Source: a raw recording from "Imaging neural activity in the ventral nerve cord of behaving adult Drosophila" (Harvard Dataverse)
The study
The authors open the dorsal thorax of adult flies, removing flight muscle and part of the gut, to image nerve cord neurons by two-photon microscopy while the fly can still move its legs.

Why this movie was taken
It is one whole trial of many, collected to assess the functional properties of the DNa01 descending neuron pair (split-GAL4 SS00731), whose axons project to leg neuromeres. An adult female is tethered on an air-supported ball. Left: x-z cross-section of the neck connective; cyan is GCaMP6s (calcium), red is tdTomato (activity-independent), white is both. Cyan rising relative to red reports calcium; shared shifts or changes suggest tissue motion. Spots are not individually identified and may include other axons; the fly's left/right is unrecorded. Horizontal scale 0.166 µm/px; vertical is depth, scale unknown. Right: infrared side view, one snapshot per frame; computed yellow tint marks pixels that moved; black where video is missing. 350 frames, 0.669 s apart, 0-233.5 s; each averages 2 scans, smoothed, with no motion correction added. Steps and walking direction are not resolved. Air puffs at 207.7, 210.9 and 213.6 s; otherwise behaviour is spontaneous.

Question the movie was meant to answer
Does calcium in these axons change over the trial, is it similar across axons, and how, if at all, does it relate to the fly's movements?

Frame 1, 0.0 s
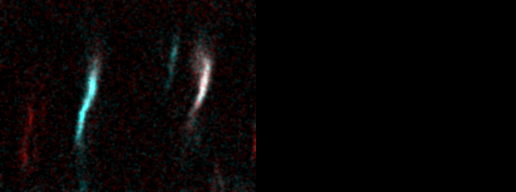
The neck connective carries descending commands from the brain to the nerve cord, and this plane cuts across some of its axons. DNa01 is a left-right pair of descending neurons whose axons run to the leg neuromeres, where they can influence leg motor circuits. When such a neuron spikes, voltage-gated channels admit calcium, which GCaMP6s reports with a decay of a second or more, so these frames follow firing bouts rather than single spikes or steps. In other studies, DNa01 is linked to turning, which predicts that the two sides may sometimes differ. The trial asks whether they do, and whether calcium follows movement, first spontaneous and later with air puffs.

Two axons dominate, one on each side, as expected for the pair, though their identity is unconfirmed; their length in depth partly reflects axial blur. One has GCaMP well above tdTomato, while the other has the two nearly balanced. The first may hold more calcium, or simply express more GCaMP; only changes over time can separate these. A fainter, GCaMP-dominated process lies medial to the balanced axon, and weak tdTomato-rich profiles lie at the lateral edges, possibly other neurons. Behaviour video is missing here, so whether the fly is resting or walking is unknown.

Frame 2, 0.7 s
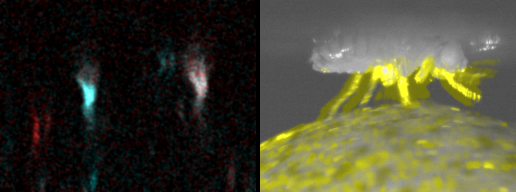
The fly is active when the behaviour video begins: several legs carry the movement tint, and so does much of the ball's surface, so the legs are probably driving the ball as in walking. Because the first frame had no video, this could be a bout already under way or one that has just begun.

In the neck, both main axons became shorter, broader and dimmer, in GCaMP and tdTomato alike, and the medial process blurred too. Calcium cannot change an axon's shape or its tdTomato, so the connective has probably shifted or deformed as the fly moved, carrying different stretches of axon through the plane. Averaging two scans would smear them further.

The ratio between the markers is the safer guide, and it keeps its pattern: one axon is still GCaMP-dominated, though paler at its upper end, and the other is still near balance. That gives no clear sign of a calcium rise with this movement, but a single step cannot exclude a small or slow one.

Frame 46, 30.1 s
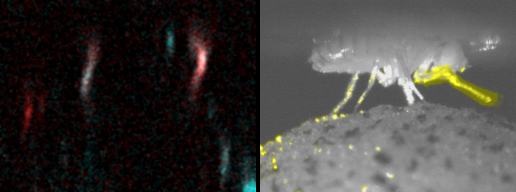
Calcium falls in both main axons as walking breaks up and then stops. Legs and ball move almost continuously until about 25 s, then only intermittently, with the last ball movement at 27.4–28.1 s. The first axon's ratio is already sliding from 24.8 s and its partner's from 26.1 s, so firing probably dropped as walking faltered rather than only at the halt. By 30.1 s the fly stands on the ball while the forelegs, extended clear of it, sweep, probably grooming; the first axon has slipped slightly below balance and its partner is tdTomato-dominated. The medial process stays GCaMP-dominated, arguing against a general GCaMP loss. So the first axon's early GCaMP excess was not just expression.

The pair did not always change together during walking. Between 0.7 and 6.0 s the first axon's ratio nearly halved and then recovered, while the second's barely changed. From about 10 s the second's ratio dipped, lowest at 16.1 s, and doubled by 18.7 s, while the first stayed near twice balance. Turning might explain this, but direction is unresolved. Matching double profiles on both sides reflect displacement between averaged scans, not branching.

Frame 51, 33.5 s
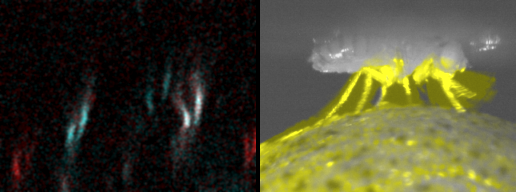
Calcium rises in both main axons as the fly resumes walking, the converse of the earlier fall. At 30.8 s only the extended leg is clearly moving, the ball is nearly still, and both axons remain low in GCaMP relative to tdTomato. By 31.4 s many legs and the ball are moving. The first axon shifts toward GCaMP around then and is GCaMP-dominated by 32.8 s; its partner goes from tdTomato-rich to near balance, tipping slightly toward GCaMP by 33.5 s. The second axon's apparent lag could reflect its lower starting ratio.

Tissue motion is a poor explanation: the connective's large displacement at 30.8 s doubled the profiles without raising the ratio, while the medial process stays GCaMP-rich and the lateral profiles tdTomato-rich. Descending firing probably increased around walking onset, and GCaMP6s built up over the following second or two. This sensor lag and the sampling leave open whether firing preceded the first steps, and therefore whether it drove them. That single-leg movement brought no such rise suggests a link to walking rather than any leg motion.

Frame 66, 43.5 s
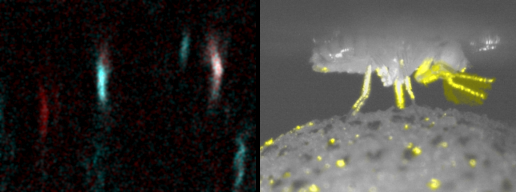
Calcium in the two main axons comes apart during the walking bout, so the pair is not simply reporting "walking" on both sides. The second axon is near balance with GCaMP at 34.1–34.8 s, falls to about 0.6 of balance by 38.1 s, and only partly recovers by 41.5 s, although legs and ball keep moving. Over the same period the first axon's ratio climbs from about 1.6 at 33.5 s to 2.6 at 40.1 s. Both shift and deform together, so tissue motion should not push the two ratios in opposite directions; firing probably dropped in the second axon while it rose in the first. This resembles the earlier dip at 10–16 s. A turn could explain it, but direction is not resolved.

By 43.5 s the ball is almost still and movement is concentrated in the forelegs, held clear of it, probably grooming. Legs and ball were still moving in the frame before, at 42.8 s, so this stop is under a second old and the first axon's high calcium says nothing yet about continued firing; the sensor has not had time to decay. The deep GCaMP-rich process beyond the second axon was probably carried into view by lateral displacement.

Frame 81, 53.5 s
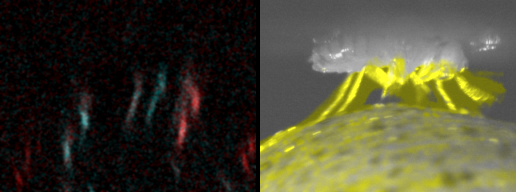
Calcium in both main axons outlasts the walking bout, then falls together, repeating the pattern of the earlier stop. The pause at 43.5 s was brief: legs and ball are moving again by 45.5 s, with the first axon GCaMP-dominated and its partner near balance through 48.2 s. At 50.2 s the ball is almost still and a leg is extended clear of it, probably grooming, yet both axons keep high ratios. By 52.2 s, with that leg still moving, the first axon is nearly balanced and the second tdTomato-dominated. Firing probably dropped around the stop, with GCaMP6s decay accounting for the delay, which also explains how calcium could bridge the short pause.

By 53.5 s walking has resumed vigorously. The first axon tips slightly back toward GCaMP, while the second remains low, perhaps because the sensor is still building up or because the pair is diverging again. The medial process stays GCaMP-rich throughout, so displacement alone does not explain the fall. The paler process beside it appears when the connective shifts, as at 46.8 s, and is probably another neurite carried into the plane.

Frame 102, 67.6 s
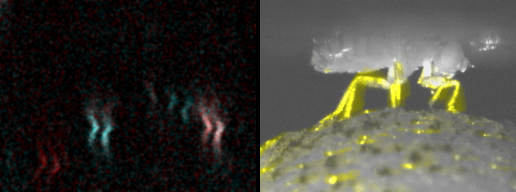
Walking recruits the first axon at once and the second about a second later, and a brief halt then drains them at different rates. From the onset at 53.5 s the first axon's ratio doubles within two frames, from 0.9 to 1.9, while its partner stays strongly tdTomato-dominated. Only from 54.9 s does the partner rise, to about 0.65 at 55.5 s, well above its starting level though still tdTomato-tinged.

At 56.2–57.5 s the fly stands almost still. The second axon falls back quickly, as at earlier stops, but the first declines more slowly than before, and so may still be firing. Both then fall together to 59.5 s as walking restarts weakly, and climb again with vigorous movement from 60.2 s. From 65.6 to 66.9 s the first axon regains its GCaMP excess as the second slips further below balance, a modest opposite change.

A shared displacement should not delay one side's rise, and the medial process stays GCaMP-rich. Drive to the two sides therefore probably differs in timing and strength, as turning might require, but direction is unresolved. Both sides follow the moving and resting periods loosely.

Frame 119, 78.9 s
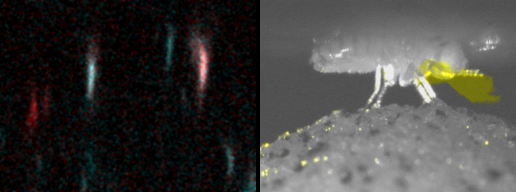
Both main axons carry raised calcium through another walking bout and then begin to lose it together, slightly before the fly stops. Legs and ball move from 68.2 to 78.3 s with no full halt, while the first axon stays GCaMP-dominated. Its partner fluctuates between a tdTomato tinge and near balance, reaching balance at 76.9 s, although its core is saturated there and the ratio is less reliable. The difference in absolute ratio need not mean unequal firing, because the axons may differ in how much of each marker they express.

From 77.6 s both ratios fall, while the legs still step and the ball still turns; the ball comes to rest only at 78.9 s, when the moving legs are the forelegs, extended clear of it and probably grooming. By then the first axon has paled toward balance and the second is clearly tdTomato-tinged, while the medial process keeps its GCaMP excess. Because the sensor can only delay a fall, firing in both axons probably dropped about a second before the halt. That order would fit a loss of walking drive preceding the stop, but one event cannot show cause.

The crossed, doubled profiles at 71.6 s reflect displacement during and between scans; the motion is strong, yet the axons' ratios barely change.

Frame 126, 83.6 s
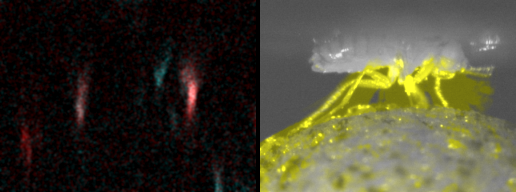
Calcium in both main axons drains to its lowest level since the last bout while the fly stands nearly still, then has barely recovered as vigorous movement begins. The extended leg moves at 79.6 s, but from 80.3 to 82.3 s only its tip stirs. Over the same few seconds the first axon passes from a mild GCaMP excess through near balance to a tdTomato tinge, and the second deepens in tdTomato. This gradual decline suits GCaMP6s decay after firing dropped. The medial process keeps its GCaMP excess, and a large displacement at 80.3 s carries extra neurites into view with no visible limb movement, without reversing the trend.

Legs and ball are moving by 83.0 s, and strongly by 83.6 s, yet both axons remain tdTomato-tinged. The second's slightly paler core could be an early calcium rise or mere fluctuation. Calcium therefore does not visibly precede this onset; sensor lag could hide firing that began with or just before it.

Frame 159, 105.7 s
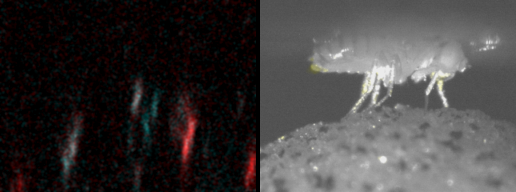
Walking engages both main axons promptly but favours the second, before the balance swings sharply to the first. Within about 2 s of the onset, by 85.0 s, the second axon's ratio has doubled to near balance, while the first has risen only modestly and stays tdTomato-tinged. The first then slips back at 87.0 s, with legs and ball moving strongly, and crosses into a mild GCaMP excess only at 88.3–89.6 s. Sensor lag alone does not explain that dip, so drive to the first axon was probably weak or interrupted early in the bout.

From 91.0 to 95.0 s both are near balance. Between 95.7 and 97.0 s the first axon's ratio more than doubles, to a clear GCaMP excess, while its partner slips below balance. Displacement doubles both axons then, but it should not move one ratio alone. Drive probably shifted from one side to the other, perhaps with a turn, though direction is unresolved.

The first axon peaks at 101.0 s, while the ball is still turning. By 101.7 s the ball is nearly still and the hindlegs are sweeping, probably grooming, which lasts until 103.7 s. Both axons drain through it: the second to strong tdTomato dominance by 105.7 s, the first more slowly, to about balance. Hindleg movement therefore does not sustain the activity, though slower decay in the first could include some lingering firing.

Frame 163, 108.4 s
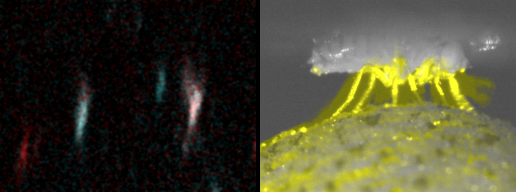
Calcium rises in both main axons within about 1.5 s of vigorous movement starting, most strongly in the second. At 106.4 s the fly is still nearly motionless, the second axon is strongly tdTomato-dominated and the first lies just below balance, with no calcium rise ahead of movement. In the first moving frame, at 107.0 s, the second axon's ratio already climbs from 0.22 to 0.39 while the first's has not changed. By 108.4 s the second has reached 0.80, nearly a fourfold rise, and the first has gone from near balance to 1.3. The second's advantage partly reflects how far it had drained, because the first entered the bout with calcium still raised from the last one.

This course suits GCaMP6s building up after firing increased around the onset; firing less than a second before the first steps remains possible. The medial process stays GCaMP-rich and the lateral profile tdTomato-rich, so the large displacement at 107.7 s does not explain the rise. The extra medial profile returns at 107.0 s while the main axons are single, favouring a separate neurite over a displaced copy.

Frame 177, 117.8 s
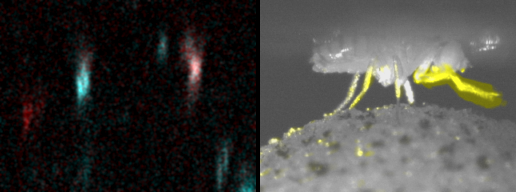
Both main axons stay loaded with calcium through a sustained walking bout, then separate around its end. With legs and ball moving from 107.0 to 117.1 s, the second axon hovers between 0.75 and 1.1 of balance and the first keeps a GCaMP excess of 1.1 to 1.9. Their small swings are partly opposed: the first is highest near 112.4 s, when the second is a little below balance, and the second is highest at 113.7 s as the first eases.

From 115.7 s the second axon slides, reaching 0.79 by 117.1 s while the fly is still moving and about 0.65 at 117.8 s, when the ball is almost still and the forelegs are extended and moving, probably grooming. The first changes little until 117.1 s, then steps up to about twice balance at 117.8 s. The second's decline therefore begins before the halt, and the first's rise coincides with it.

The large displacement at 117.1 s makes the exact size of that step uncertain, but shared motion should not lower one ratio and raise the other. Drive may have shifted toward the first axon as the bout ended, perhaps with an unresolved turn. The connective's shift also brings the deep GCaMP-rich process back into view.

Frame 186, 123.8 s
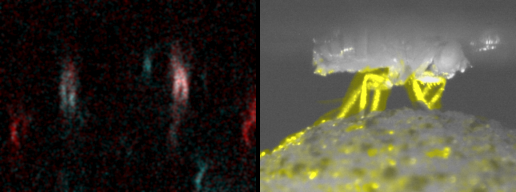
Calcium in the two main axons moves in opposite directions as the fly resumes movement, one of the clearest signs that they carry partly independent signals. At the stop both first decay: from 117.8 to 119.1 s, with the ball still and only an extended foreleg moving, the first axon falls from about 2.1 to 1.5 times balance and its partner from 0.65 to 0.43. That pace fits GCaMP6s clearing and does not require continued firing.

Legs and ball move strongly from 119.8 s. The first axon holds its GCaMP excess until 121.1 s and then drops, reaching balance by 123.8 s. The second starts to rise at 120.4 s, within a frame of the onset, and doubles to about 0.84 by 122.4 s, across a brief lull at 121.8 s. It then turns down again as movement becomes intermittent.

Drive probably shifted from the first axon toward the second, perhaps with a turn, but direction is unresolved. Falling calcium during movement again shows that walking alone does not set the first axon's level. Displacement doubles both axons at 123.1 s, but the ratio trends begin earlier and the medial process stays GCaMP-rich.

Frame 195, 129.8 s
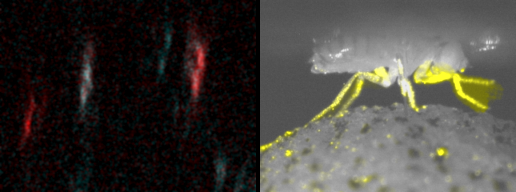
Calcium drains from both main axons while the fly stands still, the cleanest stop so far because from 125.1 to 128.5 s all visible legs rest almost motionless, with no grooming. The second axon is already tdTomato-tinged at 124.4 s, as movement wanes, having fallen since 122.4 s, and becomes strongly tdTomato-dominated by 126.5 s. The first falls less far, from a mild GCaMP excess at 124.4 s to a tdTomato tinge by 127.8 s. Firing probably dropped as movement faded, with GCaMP6s decay setting the pace. The medial process keeps its GCaMP excess, and the connective shifts at 127.1 s without visible leg movement, doubling the profiles but not reversing the trend.

At 129.1 s the legs and ball burst into movement, but only for one frame: by 129.8 s the ball is almost still again and a foreleg sweeps clear of it. The first axon's ratio edges up from 0.78 to 0.96, while the second stays near 0.3 throughout. So a burst of less than a second barely engages the pair, or engages the first alone and weakly, and a sustained bout may be needed to load calcium visibly.

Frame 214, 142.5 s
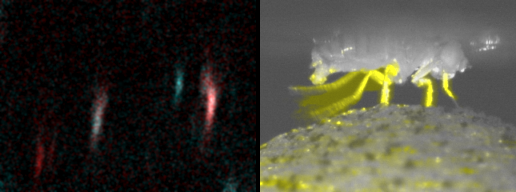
Calcium stays low in both main axons during foreleg grooming, and rises only weakly once the fly moves its legs and the ball together. After the burst at 129.1 s, forelegs sweep clear of a nearly still ball until about 133.8 s. The first axon peaks just above balance at 130.5 s, probably left over from that burst, then falls below it, and its partner drains to strong tdTomato dominance. Grooming with these legs therefore does not sustain activity in either.

Legs and ball move from 135.1 s. For about 1.5 s neither ratio clearly changes, though the axons are bent and doubled then and the first axon's ratio is less certain. The second then climbs slowly, from 0.2 to about 0.45 by 139.8–140.5 s, while the first reaches 1.4 at 139.8 s. Both stay well below their levels in earlier bouts, so vigorous leg movement can come with modest recruitment.

From 141.2 to 142.5 s the first falls back below balance, while the second holds near 0.5, its highest of the bout. Hindlegs now sweep behind the body while the ball still turns, so movement of the ball and hindleg grooming or kicking overlap.

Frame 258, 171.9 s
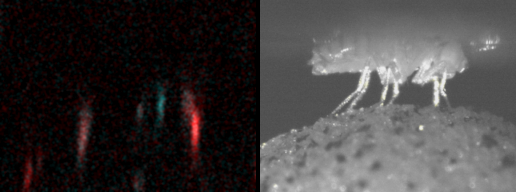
Calcium drains from both main axons and stays at a steady floor through the longest rest so far. The ball stops at 143.2 s, but the hindlegs keep sweeping until about 153.9 s, probably grooming or kicking. Through those 10 s the first axon falls from 0.7 of balance to about 0.5 by 147.8 s and the second from nearly 0.5 to 0.2 by about 151 s, slightly slower than at earlier stops. That hindleg movement therefore does not sustain the activity, making it a less likely cause of the second axon's level at 142.5 s.

From 154.5 to 171.9 s the fly stands with only slight stirring, and no walking bout interrupts it. Both ratios hold flat, near 0.5 in the first axon and 0.2 in the second. More than 17 s should outlast GCaMP6s decay, so this approximates each axon's resting level. The second remains more than twice as tdTomato-dominated at rest, so part of the pair's offset is probably expression, or tonic firing in the first. Measured against these floors, both axons have risen about fivefold in strong walking bouts, so they are more alike than their raw ratios suggest. The connective bends and doubles the profiles with little limb movement, yet the low ratios persist and the medial process stays GCaMP-rich.

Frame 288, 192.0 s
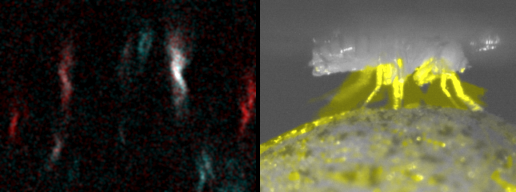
Calcium rises sharply in the second axon as the fly launches into vigorous movement, while its partner stays low. This is the most lopsided recruitment of the pair so far. Until 190.0 s the second axon keeps its resting ratio, even through a brief leg and ball movement at 180.0 s and hindleg sweeps behind the body from 180.6 to 188 s, probably grooming. The first axon even slips a little, to about 0.4, during those sweeps.

Legs and ball start moving strongly in the frame at 190.7 s, when the second axon has barely left rest. Its ratio then doubles by 191.3 s and reaches balance by 192.0 s, although its core is near saturation: a more than fourfold rise in about 1.5 s. The first keeps its resting tdTomato tinge, so the pair's resting offset has reversed. Calcium does not visibly rise ahead of the movement; firing that led it by less than a second would be hidden by the frame length and the sensor's rise.

Both axons bend with the connective, yet only one changes ratio, and the lateral profiles stay tdTomato-rich, so motion is a poor explanation. Descending drive probably favoured the second side, as a turn might require, though direction is unresolved. Vigorous leg movement does not by itself engage the first axon.

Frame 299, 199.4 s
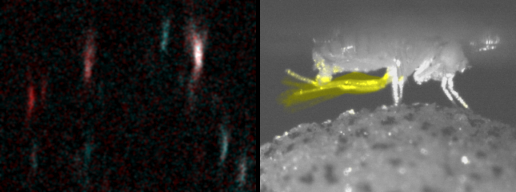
Calcium in the second axon stays high long after the vigorous movement ends, while the first axon never joins in. The ball stops at 193.4 s, when the second axon is just above balance, and it is still above balance at 194.7 s. It then eases to 0.9 at 196.7 s and 0.77 at 199.4 s, several times its resting level. At most earlier stops the excess in this axon fell with a time constant of about 2 s; here it needs more than 10 s. Sensor clearance alone is therefore a poor explanation, and pixels outside the saturated core fade just as slowly. The second axon probably kept firing, at a declining rate, while the fly stood.

The first axon stays tdTomato-tinged at its resting level or slightly below, so this bout recruited one side almost alone. A one-sided drive without walking could be a steering signal that is not carried out; in other work, the related neuron DNa02 keeps responding to lateralised odour in standing flies [PMC12279373]. The hindlegs sweep beneath and behind the abdomen from 197.4 s, probably grooming, but the slow decline began earlier, so they neither restore nor explain it. Displacement at 198.0 s does not break the trend, and the medial process stays GCaMP-rich.

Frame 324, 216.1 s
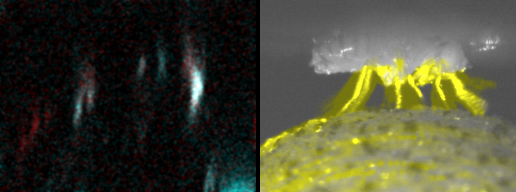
Calcium rises first in the first axon, then in the second, so the pair's balance reverses across the air-puff period. During hindleg grooming at 200.0–202.7 s the second axon is still fading and the first is at rest. Legs and ball move from 203.4 s, and the first axon doubles to balance by 204.7–205.4 s while the second does not rise: a spontaneous, one-sided recruitment before the first puff at 207.7 s.

Legs and ball stir around that puff, then the fly stands. The first axon climbs to a GCaMP excess by 210.1 s and holds it until 213.4 s, interrupted only by a small movement at 211.4 s. Sensor clearance should have lowered it, so it probably kept firing. The second gains a little after the first puff, and more after the second at 210.9 s, from 0.6 to 0.83.

Vigorous movement follows the third puff at 213.6 s. The second axon rises to 1.22 by 216.1 s, its strongest GCaMP excess yet, while the first falls from 1.34 to 0.84 at 215.4 s and has only started back by 216.1 s. Displacement doubles the first axon in some of these frames but not at 215.4 s. Puffs probably shifted drive toward the second side, directly or through evoked walking or turning; three puffs in one trial cannot separate these.

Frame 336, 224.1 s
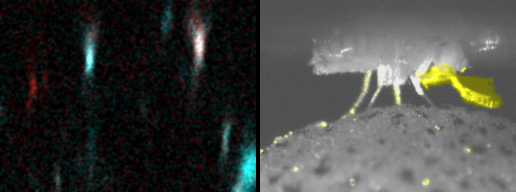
Calcium builds in the first axon within a few seconds of the last puff, while the second dips and then partly recovers, so both are high by the end of the bout. From 216.1 to 217.4 s the first climbs from balance to a clear GCaMP excess with legs and ball moving, and it keeps rising to about 2.5 times balance by 223.4 s, as high as at the start of the trial. Its drop after the third puff was therefore a transient of about 3 s.

The second axon holds its post-puff peak of about 1.2 until 218.8 s, as the ball slows, then falls to 0.8 by 220.1–220.8 s although vigorous movement has resumed, while its partner still rises. It returns to about balance at 221.4–223.4 s. The puff-linked peak was therefore transient, but the axon did not disengage from the bout. The opposite changes may reflect a turn, but direction is unresolved.

The connective shifts between moving and still frames, carrying the deep GCaMP-rich process in and out of view, yet the opposite ratios hold in both positions. At 224.1 s the ball has stopped and only the forelegs move much; both ratios have just begun to fall.

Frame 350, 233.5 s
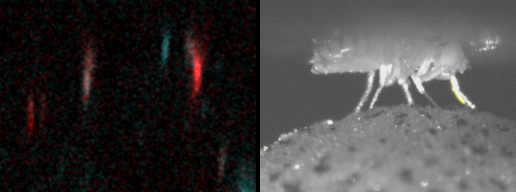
Calcium drains from both main axons as the fly turns from walking to foreleg grooming and then rests, so the trial ends with the pair near its earlier resting ratios. The ball stops at 224.1 s. The first axon loses its GCaMP excess by 226.8 s and the second is clearly tdTomato-rich by then, both falling with a time constant of about 2 s; both are low by 230.2 s and stay so. Firing probably dropped around the stop, with GCaMP6s decay pacing the fall. Forelegs sweep vigorously until about 231 s without sustaining it, further evidence against a general leg-movement signal.

A broad, deep GCaMP signal without matching tdTomato brightens strongly at the lateral edge beside the second axon from 226.1 to 229.5 s, during the grooming, and has faded by the end. The connective is displaced at that time and may carry this unidentified structure into view, although similar sideways shifts earlier exposed less of it, so activity is also possible. It is not one of the two main axons, whose ratios fall meanwhile. The medial process stays GCaMP-rich, even through the doubling at 228.8 s.

Overall, calcium in the pair follows walking with a lag of a second or two but often differs between sides, compatible with turning but not proof of it.

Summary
Descending axons in the neck carry brain commands to the leg circuits of the nerve cord. When they fire, calcium enters and GCaMP6s brightens relative to tdTomato, fading over seconds, so the ratio tracks firing bouts rather than steps. Two main axons, probably the DNa01 pair, gained calcium in many walking bouts (31–33 s, 107–108 s) and lost it after most stops (25–30 s, 50–53 s, 77–83 s, 124–128 s, 224–230 s), usually with a time constant near 2 s. During the unbroken rest at 154–179 s, both stayed at a flat floor. Above that floor each rose about five- to sixfold at its highest, so the lasting offset between them is probably largely expression.

The sides often diverged. The first axon rose at 53.5–54.2 s while its partner stayed low, and climbed at 34–40 s as its partner fell. The second rose almost alone at 190.7–192.7 s. Around the air puffs, the first rose beforehand, by 204.7 s; after the third puff the second peaked at 216.1 s as the first dipped, then the first climbed while the second fell and partly recovered. The connective shifted repeatedly, but shared motion does not readily explain opposite ratio changes.

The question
Partly answered. Calcium clearly changes in both main axons: compare 108.4 s, when the fly moves vigorously and both ratios are raised, with 171.9 s and 233.5 s, when it rests and both are low. The axons are only partly similar: over the whole trial their ratios correlate (about 0.7), mostly because both follow walking and rest, but within walking the correlation is weak (about 0.2). Each follows ball movement best after a lag of 1 to 2 s, as expected of a slow sensor. Calcium is much less associated with grooming.

At no onset from a clear stop (31.4, 53.5, 83.6, 107.0, 190.7, 203.4 s) did calcium visibly rise before movement, though firing leading by less than a second would be hidden. Before the stop at 78.9 s it was already falling. Turning and causation remain unresolved, because direction is not measured. Puff effects cannot be separated from evoked walking. The axons' identity is also unconfirmed.

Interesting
1. Activity sometimes passes from one main axon to the other (95.7–97.0 s, 120–124 s, 214–220 s). The two sides may compete, or receive opposite steering drive; recordings in walking flies link right-left differences in DNa01 and DNa02 to rotation [PMC12279373]. I am fairly sure of the divergence but unsure of its cause. Ball rotation recorded with faster imaging would test steering; silencing one side would test competition.

2. Leg movements that look like grooming do not raise calcium in either axon (130–134 s, 181–188 s, 225–230 s). The pair may select walking-related circuits rather than leg motion in general. I am moderately sure. Scored grooming and walking bouts, with leg load varied on and off the ball, could separate command from sensory feedback.

3. One axon can stay active while the fly stands: the second fades over more than 10 s after 193.4 s, and the first holds its excess at 209–213 s. Sensor decay is too fast to explain this. It may be a steering drive that is not acted on, which is a guess. Electrical recording from standing flies would test it.

4. The connective shifts while the visible legs are nearly still (80.3 s, 127.1 s). Gut, neck or proboscis movements may pull on it. The displacement is clear; its source is a guess. Filming the head and abdomen during imaging, then immobilising the proboscis, would test this.

